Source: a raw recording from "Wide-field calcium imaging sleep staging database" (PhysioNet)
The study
A collection of GCaMP recordings of 12 mice at 16.81 Hz, scored by the authors in 10 s epochs as wake, NREM sleep, REM sleep or artefact, for sleep staging from cortical calcium signals.

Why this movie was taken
It is one recording of many, not chosen for what it shows. This minute was picked to hold a change of state if there was one. Mouse Ms12 is filmed live, with the whole dorsal cortex in one view, front apparently up. The authors scored 0-30 s as NREM sleep and 30-60 s as REM sleep. No stimulus or treatment is stated; genotype and GCaMP version are not given. Grey shows processed GCaMP signal, related to calcium: mid-grey is baseline, white +4.3%, black -4.3%, with one contrast throughout; outside the brain is black. The 504 frames cover 0 to 60 s, each the mean of 2 (about 0.12 s per frame). Enlarged 4-fold; scale not recorded. Single cells are not resolved. The whole-brain mean appears to have been removed, so shared slow waves are hidden and regions can look opposed.

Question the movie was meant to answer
How, if at all, does the pattern of calcium signal across the dorsal cortex differ over time and between the scored states?

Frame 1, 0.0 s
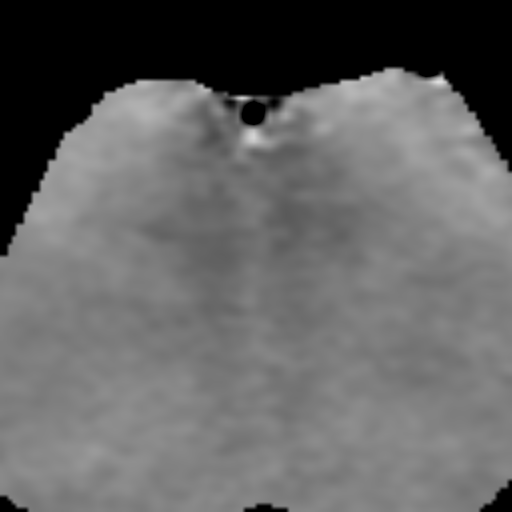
The dorsal cortex of a living mouse, both hemispheres, is at a quiet moment of sleep that the authors scored as NREM. Frontal and motor areas lie toward the nose, somatosensory areas to the sides, retrosplenial cortex along the posterior midline and visual areas behind. GCaMP brightens when calcium enters active cells, so each patch probably pools spiking and synaptic input from many neurons and their processes. In NREM, as known from other work, thalamocortical networks alternate between depolarised up states and silent down states, often as waves crossing the cortex. In REM, cholinergic drive usually suppresses these slow waves, and activity becomes more region-specific. The recording asks whether the regional pattern changes across this transition.

Here, medial frontal and motor cortex sits slightly below baseline on both sides of the midline, while anterolateral cortex is slightly above and posterior cortex is close to baseline. This rough bilateral symmetry fits hemispheres coupled through the callosum and shared thalamic input, but with the brain-wide mean removed, the medial dip means less signal than elsewhere, not necessarily silence. The sharp bright and dark spots at the front midline probably reflect vessels or the preparation edge. One frame cannot itself identify NREM.

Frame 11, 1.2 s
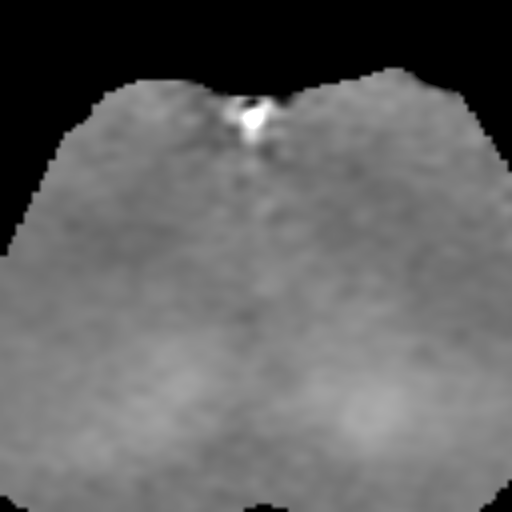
The sleeping cortex holds one bilateral pattern for most of this second, then shifts its balance of activity toward the back. From 0.2 to 1.0 s, anterolateral frontal and probably orofacial sensorimotor cortex stays above the brain-wide mean in both hemispheres, while medial motor and neighbouring somatosensory cortex stays below it. By 1.2 s that frontal excess has gone, and paired patches have risen in posterior cortex, probably parietal or medial visual areas.

The change takes about 0.2 s, too fast for a blood-flow response and consistent with a new population entering an up state, both sides being recruited together through callosal or thalamic input. Part of the frontal drop may be only relative, because a posterior rise raises the mean being subtracted. No intermediate positions appear, so a wave travelling from front to back is possible but not shown. The front-midline spot flips between extremes independently of the surrounding cortex, so it is probably not neuronal.

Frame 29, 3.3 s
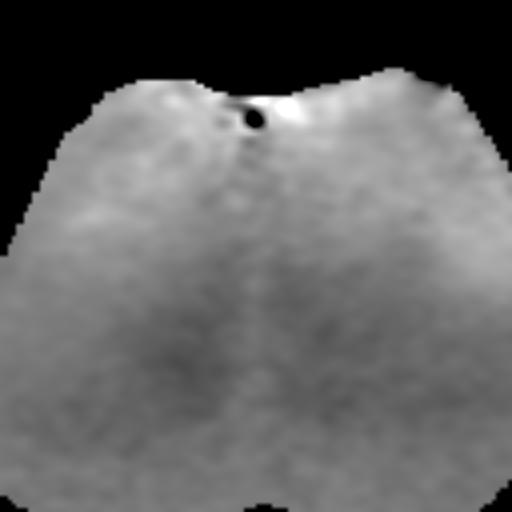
The sleeping cortex swings its balance of activity back to the front, twice and with growing strength. The posterior patches fade by 1.6 s, while somatosensory cortex dips, more deeply in one hemisphere, and by 1.9 s regional differences have nearly gone. Frontal and anterior sensorimotor cortex then rises on both sides at 2.3 s, weakens through 2.6 and 3.0 s, and rises again more strongly at 3.3 s, as parietal and neighbouring medial posterior cortex falls well below the mean.

Two frontal rises about 1 s apart fit the slow or delta rhythm of NREM, in which frontal networks probably enter up states while posterior networks lag or stay down. Two cycles cannot establish a rhythm, though. The posterior trough may be partly produced by mean removal, and the near-uniform moments could be shared activity or shared silence. The trough's location also differs, lateral posterior at 2.3 s and more medial at 3.3 s, so successive events probably recruit different networks rather than repeat one fixed pattern.

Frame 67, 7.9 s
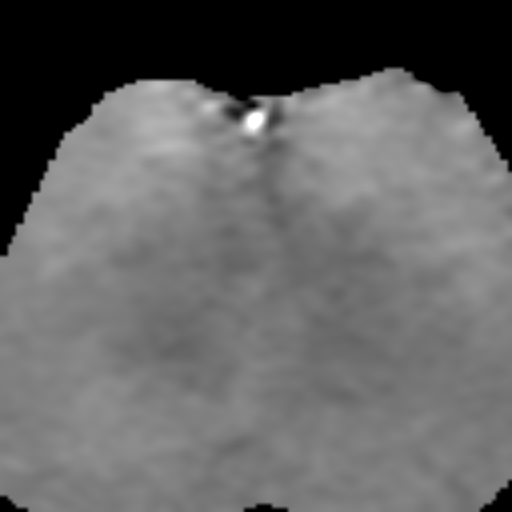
The sleeping cortex keeps returning to one front-to-back imbalance, rather than switching to a new pattern. Anterolateral frontal and probably orofacial sensorimotor cortex rises further on both sides and stays high from 3.5 to 4.2 s, with a broad trough across somatosensory and parietal cortex behind it. It dips at about 4.3 s and pulses again at 4.6 s as parietal cortex drops once more. The contrast weakens at 4.9 s and is low by 5.6 s; the frontal excess is back around 6.3 s and strongest at 7.1 s, then fades again by 7.9 s.

The frontal networks of the two hemispheres therefore probably share repeated up states, as expected in NREM, although mean removal may exaggerate the posterior trough. The recurrence tempers my earlier emphasis on different networks: a common frontal–posterior axis persists, with variable participation along it. Medial motor cortex, for example, sits lower at 7.2 s than at 3.3 s, while the lateral excess remains, and somatosensory cortex of one hemisphere rises alone for a moment at 6.7 s. The pulses are unevenly spaced, from about 0.6 to 2.5 s, so they resemble irregular slow waves more than a regular rhythm. Nothing yet suggests a change of state.

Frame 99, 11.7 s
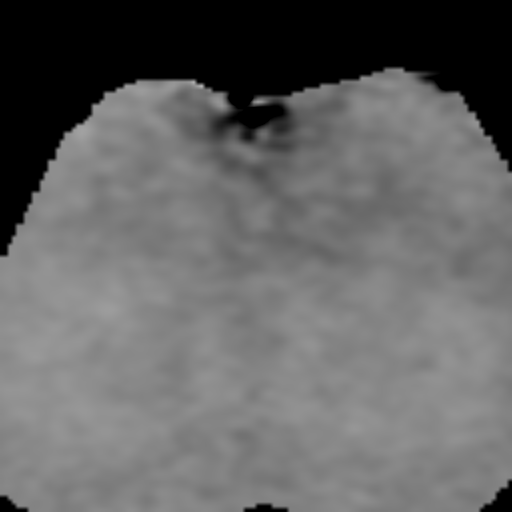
The sleeping cortex goes through frontal episodes that alternate with posterior ones, the last of them too brief to last half a second. Regional differences are small at 8.5 s, and a short frontal pulse follows at 8.7 s. From 9.3 s the frontal signal builds again, and by 9.8 s a strong excess fills anterolateral frontal and probably orofacial sensorimotor cortex on both sides. Medial motor and somatosensory cortex falls below the mean, while midline cortex, probably retrosplenial, stays slightly above it, so the cortex behind the frontal excess does not act as one block.

The frontal excess weakens at 10.4 s, and paired patches rise in posterior, probably visual or parietal, cortex around 11.0 s. At 11.3–11.4 s the frontal networks fire again on both sides over a paired parietal trough, then by 11.7 s the frontal excess has gone and a shallow posterior bias is back. Such reversals within 0.2–0.3 s suggest separate regional up states in quick succession, though a fast wave crossing the cortex in a few hundred milliseconds could also contribute, and mean removal probably deepens the opposition. The pattern still fits NREM.

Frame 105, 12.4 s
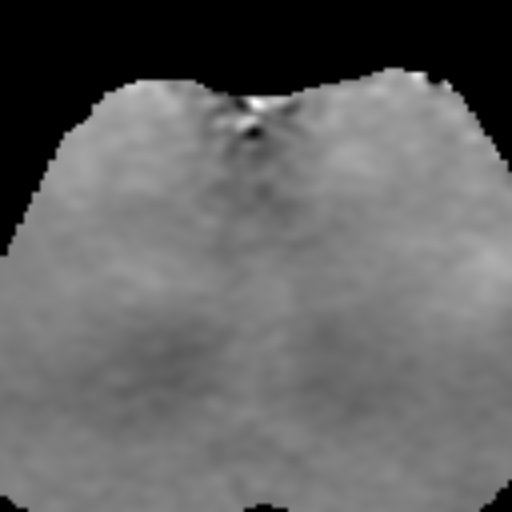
The sleeping cortex flips abruptly from a weak posterior bias to a frontal and lateral excess. Until 12.2 s, paired parietal and visual areas stay slightly above the brain-wide mean while medial frontal and motor cortex sits below it. By 12.3 s anterolateral frontal cortex has risen on both sides, and by 12.4 s lateral somatosensory cortex has joined, more strongly in one hemisphere. Parietal and neighbouring visual cortex has meanwhile become a paired trough, with the retrosplenial midline between them spared.

The near-simultaneous bilateral switch suggests that frontal and lateral networks are entering a shared up state through callosal or thalamic drive. The posterior fall is probably partly relative: GCaMP usually decays over hundreds of milliseconds, so a drop within about 0.1–0.2 s is more easily explained if strong activation elsewhere raised the subtracted mean. With no intermediate positions visible, a fast wave cannot be excluded. The frontal–posterior alternation still fits NREM.

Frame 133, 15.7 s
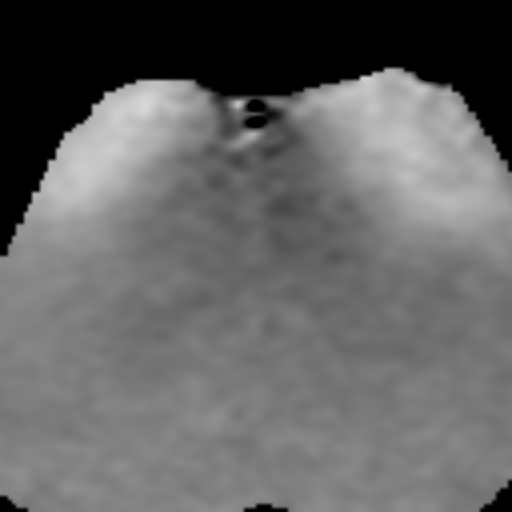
The sleeping cortex shifts briefly toward the back, then builds one of the strongest frontal imbalances so far. By 13.0 s frontal medial motor cortex has fallen below the brain-wide mean, while somatosensory and posterior areas are slightly above it. Anterolateral frontal and probably orofacial sensorimotor cortex is up on both sides at 13.5 s and fades by 14.1 s. It then rises in two pulses, peaking at 15.1 and 15.7 s with a partial dip at about 15.2 s, so the strong imbalance is made of closely spaced events rather than one smooth climb.

The parietal trough fills in between the two pulses and is shallower than before at 15.7 s, while medial motor cortex sinks further beside the rising lateral zone. A simple subtraction of the mean would move both by the same amount, so medial motor and parietal networks are probably diverging, although the method of mean removal is not stated and region-weighted removal could treat them differently. The frontal networks of both hemispheres are probably entering repeated up states whose calcium signals add up, since the second begins before the first has decayed. A brief arousal or orofacial movement could also contribute. Recurrent bilateral swings remain compatible with NREM.

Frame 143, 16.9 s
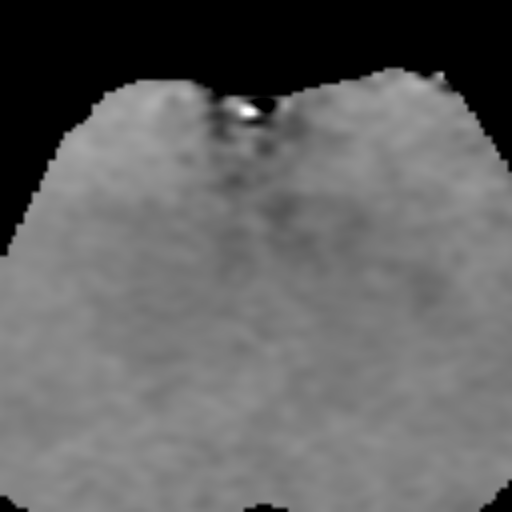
The frontal networks wind down from their strong episode, and the sleeping cortex returns toward even activity. Anterolateral frontal and probably orofacial sensorimotor cortex loses about half of its excess on both sides between 15.7 and 16.3 s, holds through 16.7 s and is only modestly raised by 16.9 s, more in one hemisphere, while the medial motor trough becomes shallower. A fall over several hundred milliseconds is what GCaMP would report if many neurons left an up state together, its slow unbinding of calcium outlasting the spiking.

Parietal cortex stays low meanwhile, more deeply in one hemisphere, from 16.0 to 16.7 s, with the retrosplenial midline spared, and has largely recovered by 16.9 s. A simple subtraction of the mean could not create this one-sided difference, so that parietal network is probably briefly less active than its partner. Region-weighted mean removal or unequal illumination could, however, produce some asymmetry. The more even end could be shared silence or shared activity. Nothing here departs from the scored NREM.

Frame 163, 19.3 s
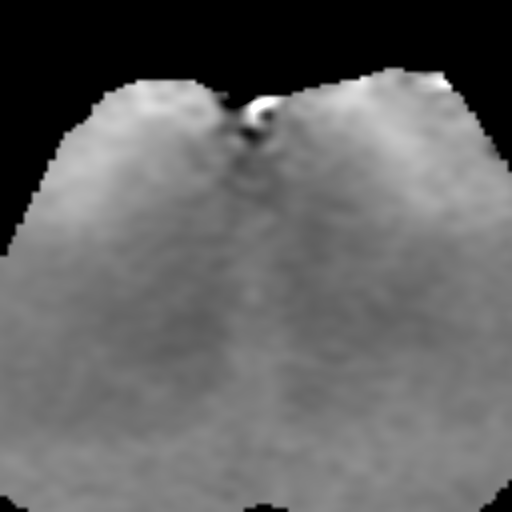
The sleeping cortex alternates between front and back: a short posterior bias at 17.3–17.4 s, a sharp bilateral frontal pulse at 17.5 s, a longer frontal episode, a second posterior event, and a return to the front. In the longer episode, anterolateral frontal and probably orofacial sensorimotor cortex rises unevenly on both sides from 17.9 to 18.5 s, with medial motor and somatosensory cortex below the mean. From 18.7 s paired posterior patches, probably visual or parietal, stand out, more strongly in one hemisphere, and by 18.9 s the frontal excess has largely gone. By 19.3 s it is back and parietal cortex is a paired trough, again sparing the retrosplenial midline.

The posterior patches are local and unequal while somatosensory cortex stays low, so a simple subtraction of the mean cannot create them; posterior networks probably entered their own short up state, with unequal recruitment across the callosum. They brighten while the frontal excess is still decaying, so a fast front-to-back wave could give the same order, but no travelling front is resolved. Return to the front within about 0.3 s suggests fresh frontal recruitment, still compatible with NREM.

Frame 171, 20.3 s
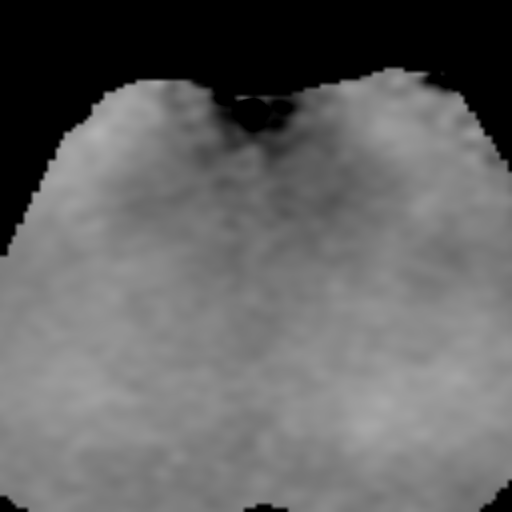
The frontal networks finish their renewed episode in steps, and the sleeping cortex tips toward the back again. Anterolateral frontal and probably orofacial sensorimotor cortex peaks on both sides at 19.4 s over a paired parietal trough. By 19.5 s that trough has largely filled in, while the frontal excess drops a little and then holds at a plateau through 19.9 s, when parietal cortex dips once more. The frontal signal then falls by more than half within about 0.25 s. A plateau followed by a quick fall suggests renewed frontal firing around 19.9 s, rather than one up state decaying passively as GCaMP releases its calcium; the quick fall may be partly relative to the posterior rise.

A posterior, probably visual, patch rises first in one hemisphere, from 20.0 to 20.1 s, and the other side joins by 20.2 s, while medial motor cortex sits below the mean. Such local, unequal patches suggest a separate posterior up state, perhaps passed across the callosum, though one delay of about 0.1–0.2 s in a slow indicator cannot show the route. Posterior events have both preceded and followed frontal ones so far, so no fixed direction of travel is established within this scored NREM.

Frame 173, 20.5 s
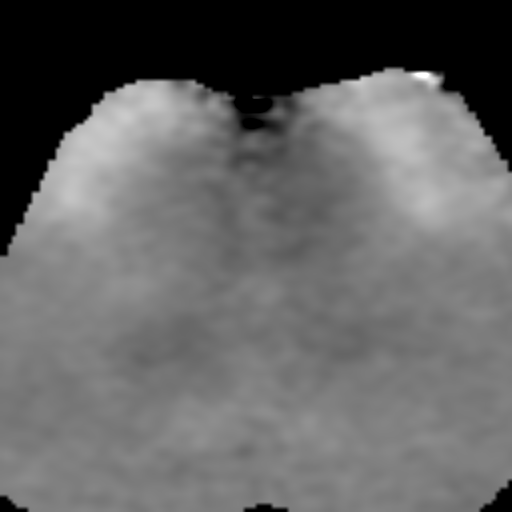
The frontal networks start another episode, and this time the handover from the back can be followed. Anterolateral frontal and probably orofacial sensorimotor cortex, only weakly raised at 20.3 s, brightens on both sides at 20.4 s and further at 20.5 s, while the unequal posterior patches fade. The excess grows in place within the same bilateral zone, with no bright front crossing the somatosensory cortex between. That favours separate recruitment of frontal neurons into an up state over a wave arriving from the back, although 0.12 s steps could miss a fast one.

Medial motor cortex was already low and stays low beside the rising zone, so it is probably not sharing this activation. At 20.4 s the low region extends back toward parietal cortex; by 20.5 s shallow paired parietal dips remain, with the midline between them nearer baseline. Those dips may be partly relative to the frontal rise. The rapid alternation still fits the scored NREM.

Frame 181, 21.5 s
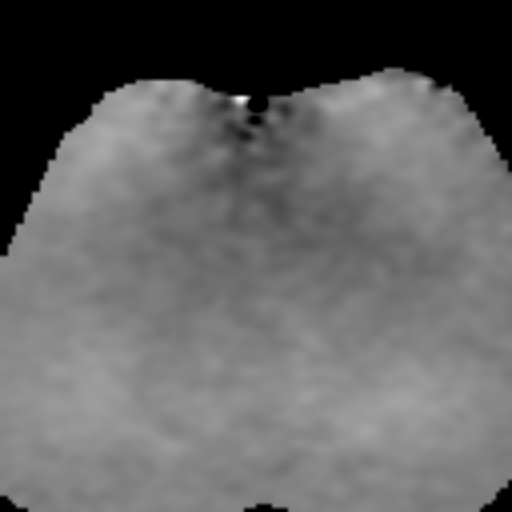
The frontal networks fire two closely spaced episodes separated by a posterior one, then the sleeping cortex hands its balance to the back again. Anterolateral frontal and probably orofacial sensorimotor cortex loses much of its excess by 20.6 s, and paired posterior, probably visual, patches stand out from 20.6 to 20.7 s, more in one hemisphere. The frontal excess returns on both sides by 21.0 s and peaks at 21.1 s. A repeat after roughly 0.6 s falls within the delta range and fits successive up states of the same bilateral population, although one interval is not a rhythm.

Between 21.0 and 21.1 s parietal cortex drops, deeper and farther laterally in one hemisphere, while the frontal excess increases only slightly. A larger subtracted mean therefore does not readily explain this trough, which probably reflects a local down state. By 21.3 s the frontal excess has collapsed and a broad posterior band has risen, including the midline between the parietal areas. It is fading by 21.5 s as the frontal signal climbs again, while medial motor cortex remains low. Frontal and posterior networks are thus trading places within 0.2–0.3 s, which still fits NREM.

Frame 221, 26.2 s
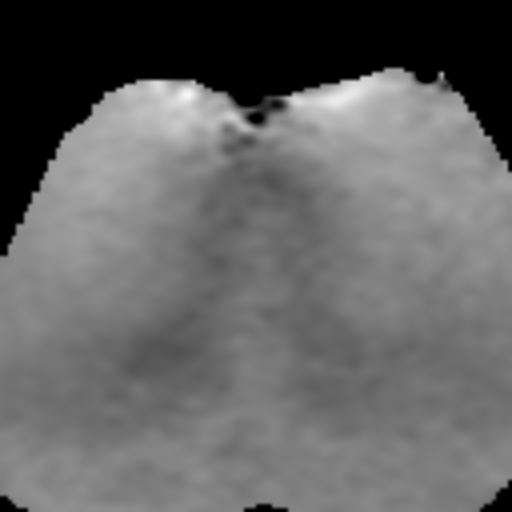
Somatosensory networks now become active on their own for brief moments, between further frontal and posterior episodes of the sleeping cortex. After a bilateral frontal pulse at 21.9 s, a faint patch rises in lateral somatosensory cortex of one hemisphere at 22.3 s and both sides are slightly raised at 22.4 s. A strong paired posterior, probably visual, event follows at 22.6–22.9 s, with the frontal excess nearly gone. Somatosensory cortex rises on both sides again at 23.1–23.2 s, most strongly at 24.4–24.6 s, probably in limb or trunk areas, and once more at 25.1–25.2 s. At 24.6 s anterolateral frontal cortex has fallen to the mean.

These local, short rises probably reflect regional up states largely shared across the callosum, although sensory input from small movements could do the same. Modest frontal pulses fall at 23.8 and 24.9 s, and a stronger one at 26.2 s, over low medial motor cortex and an unequal parietal trough. Frontal–posterior exchange is therefore not the only pattern of this sleep, but the sequence still fits NREM. The somatosensory patches brighten and fade in place, and no front is seen travelling to the frontal zone.

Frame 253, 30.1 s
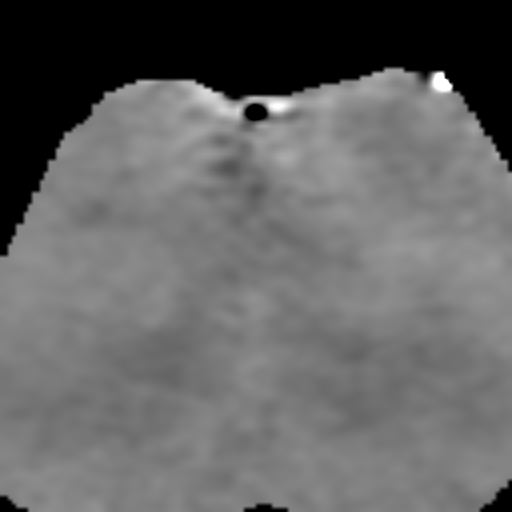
The cortical networks reach the scored NREM–REM boundary with their regional differences shrinking from both ends, though no clear switch is visible. Anterolateral frontal and probably orofacial sensorimotor cortex stays raised on both sides at 26.2, 26.8 and 27.6 s, with medial motor cortex low. The frontal excess then weakens stepwise, still clear at 28.2 s, lower at 28.7 and 29.5 s, and nearly absent by 30.1 s. Over the same two to three seconds medial motor cortex climbs from well below the mean to level with it, so the imbalance between the two frontal zones disappears.

From about 27.1 to 29.4 s retrosplenial cortex is slightly raised while somatosensory and parietal cortex is low, so front and back are not simply opposed. In other mouse imaging, retrosplenial and visual cortex becomes more active in REM, and such patterns grow more frequent just before it (PMC9653484). The rise here is faint and smaller by 30.1 s, so it is only weak support.

Rising cholinergic drive may be weakening the frontal up states. Similar lulls occurred earlier, however, and mean removal hides shared slow waves. Because scoring uses 10 s epochs, the real transition need not fall at 30 s.

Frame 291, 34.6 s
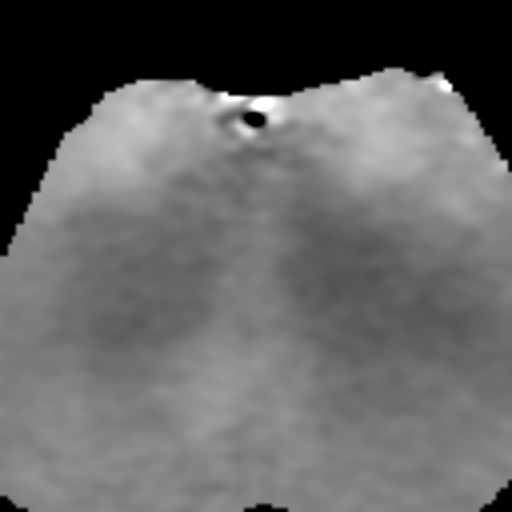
The sleeping cortex probably moves toward a steadier regional pattern, the first plausible sign of the scored REM, but it has not stopped alternating. Regional differences are very small around 30.5 s. A short frontal pulse with a parietal and somatosensory dip comes at 31.3 s, and from 32 s anterolateral frontal and probably orofacial sensorimotor cortex stays raised on both sides, rising and falling in strength. Somatosensory cortex sinks from 33 s and remains low on both sides. At 34.4 s frontal cortex peaks and parietal cortex falls sharply; by 34.6 s the parietal trough has released, at least on one side, and somatosensory cortex has become the deepest zone, while retrosplenial and neighbouring medial posterior cortex is raised between and behind the paired troughs.

Somatosensory and retrosplenial networks are therefore probably separating, since subtracting one common mean would move both alike. In other mouse imaging, REM favours retrosplenial and visual cortex, while somatosensory cortex is more active in NREM (PMC9653484). The flip at 34.4–34.6 s is as fast as the earlier NREM exchanges. The slower somatosensory decline could also contain rising blood volume: cortical arterioles dilate over tens of seconds on entering REM (PMC7758068), which would absorb light if not fully corrected.

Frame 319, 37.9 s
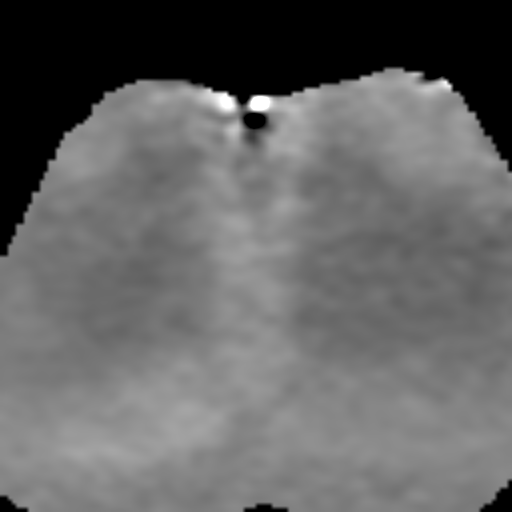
The sleeping cortex keeps its somatosensory areas quiet while activity moves from the lateral frontal cortex toward the midline. Anterolateral frontal and probably orofacial sensorimotor cortex is strong on both sides at 35.2 s, keeps pulsing to 37.5 s, then loses most of its excess within about 0.4 s and is only faintly raised by 37.9 s. The paired somatosensory trough varies in depth but is never interrupted, deeper in one hemisphere, which supports the steadier pattern suggested earlier.

From 36.9 s a raised zone, clearest at 37.3 and 37.9 s, runs along the midline from retrosplenial cortex into medial motor and probably cingulate territory, which was usually low during NREM. It thus appears before the lateral frontal excess collapses, so it is not merely what remains when that excess goes. Posterior, probably visual, cortex is also slightly raised, more in one hemisphere by 37.9 s. Cholinergic drive in REM may favour these medial networks; retrosplenial activation in REM is known from other mouse imaging (PMC9653484). At 37.9 s the medial motor part has a shallow dip on the midline between two brighter flanks, which fits paired cortex better than the sinus itself, though blood-volume change around the vessel could still contribute.

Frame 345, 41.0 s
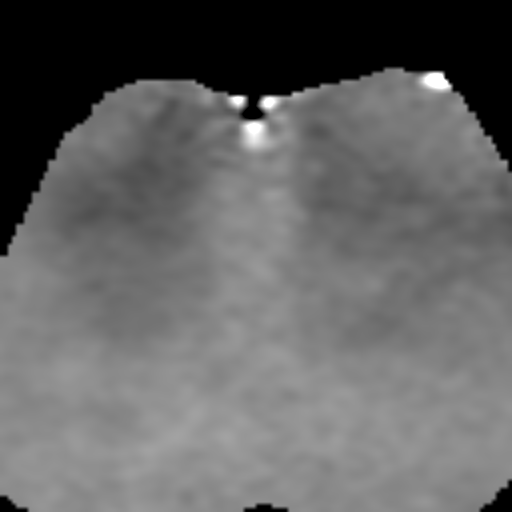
The sleeping cortex keeps its medial networks raised while the quiet zone beside them moves forward. At 38.5 s the paired somatosensory trough is deep beside a clear midline strip, from retrosplenial to medial motor cortex, and posterior, probably visual or retrosplenial, cortex is also up. The last lateral frontal excess is gone by 38.8 s. By 39.0 s the somatosensory trough is already becoming shallower, and at 39.5 s somatosensory cortex is near baseline, while low patches lie farther forward, in lateral motor cortex on both sides. By 41.0 s the low zone is deepest in lateral motor and anterior somatosensory cortex, more in one hemisphere, and anterolateral frontal cortex is now below the mean. Posterior cortex is broadly raised, and the posterior midline, probably retrosplenial, stands out around 40 s.

The steadier pattern I proposed therefore drifts rather than staying fixed. Somatosensory networks were probably recruited again, perhaps by a REM twitch, though no movement was measured, while lateral frontal networks withdrew. The midline strip, present throughout, fits sustained medial activity in REM; a vascular contribution from the sinus remains possible.

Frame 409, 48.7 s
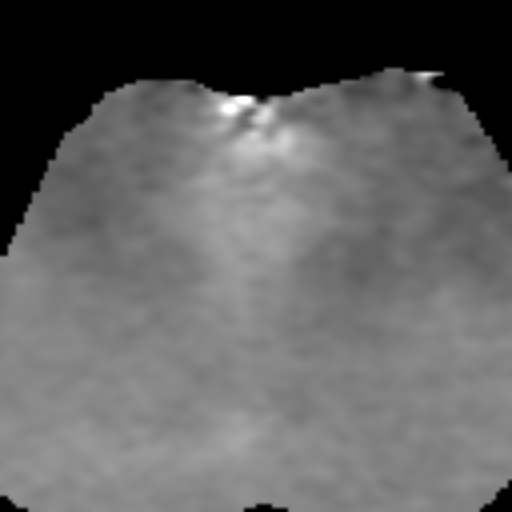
The sleeping cortex settles further into medial dominance, and by the end medial motor cortex is raised while anterolateral frontal cortex is low, the reverse of the usual NREM arrangement. Regional contrast is weak at 42.3 s. By 43.5 s posterior, probably visual and retrosplenial, cortex is broadly raised behind a paired somatosensory trough, and at 44.9 s that trough is deeper in one hemisphere beside a clear midline strip. The strip widens by about a third by 46.2 s and stays wide, so that at 48.7 s it covers medial motor and probably cingulate-adjacent cortex on both sides, with a small separate rise at the posterior, probably retrosplenial, midline. Brief frontal rises at 43–45 s barely pass the mean.

The sideways spread, with a slightly duller line on the midline itself, weakens my sinus explanation, although blood-volume change in the surrounding cortex could still contribute to so slow a shift. Neighbouring frontal zones exchanging rank is also hard to explain by subtracting a common mean. In other mouse imaging, motor cortex as a whole is suppressed in REM (PMC9653484), so the lateral fall agrees and the medial rise does not. Cholinergic drive in REM probably sustains these medial networks while large frontal up states are suppressed, but neither was measured.

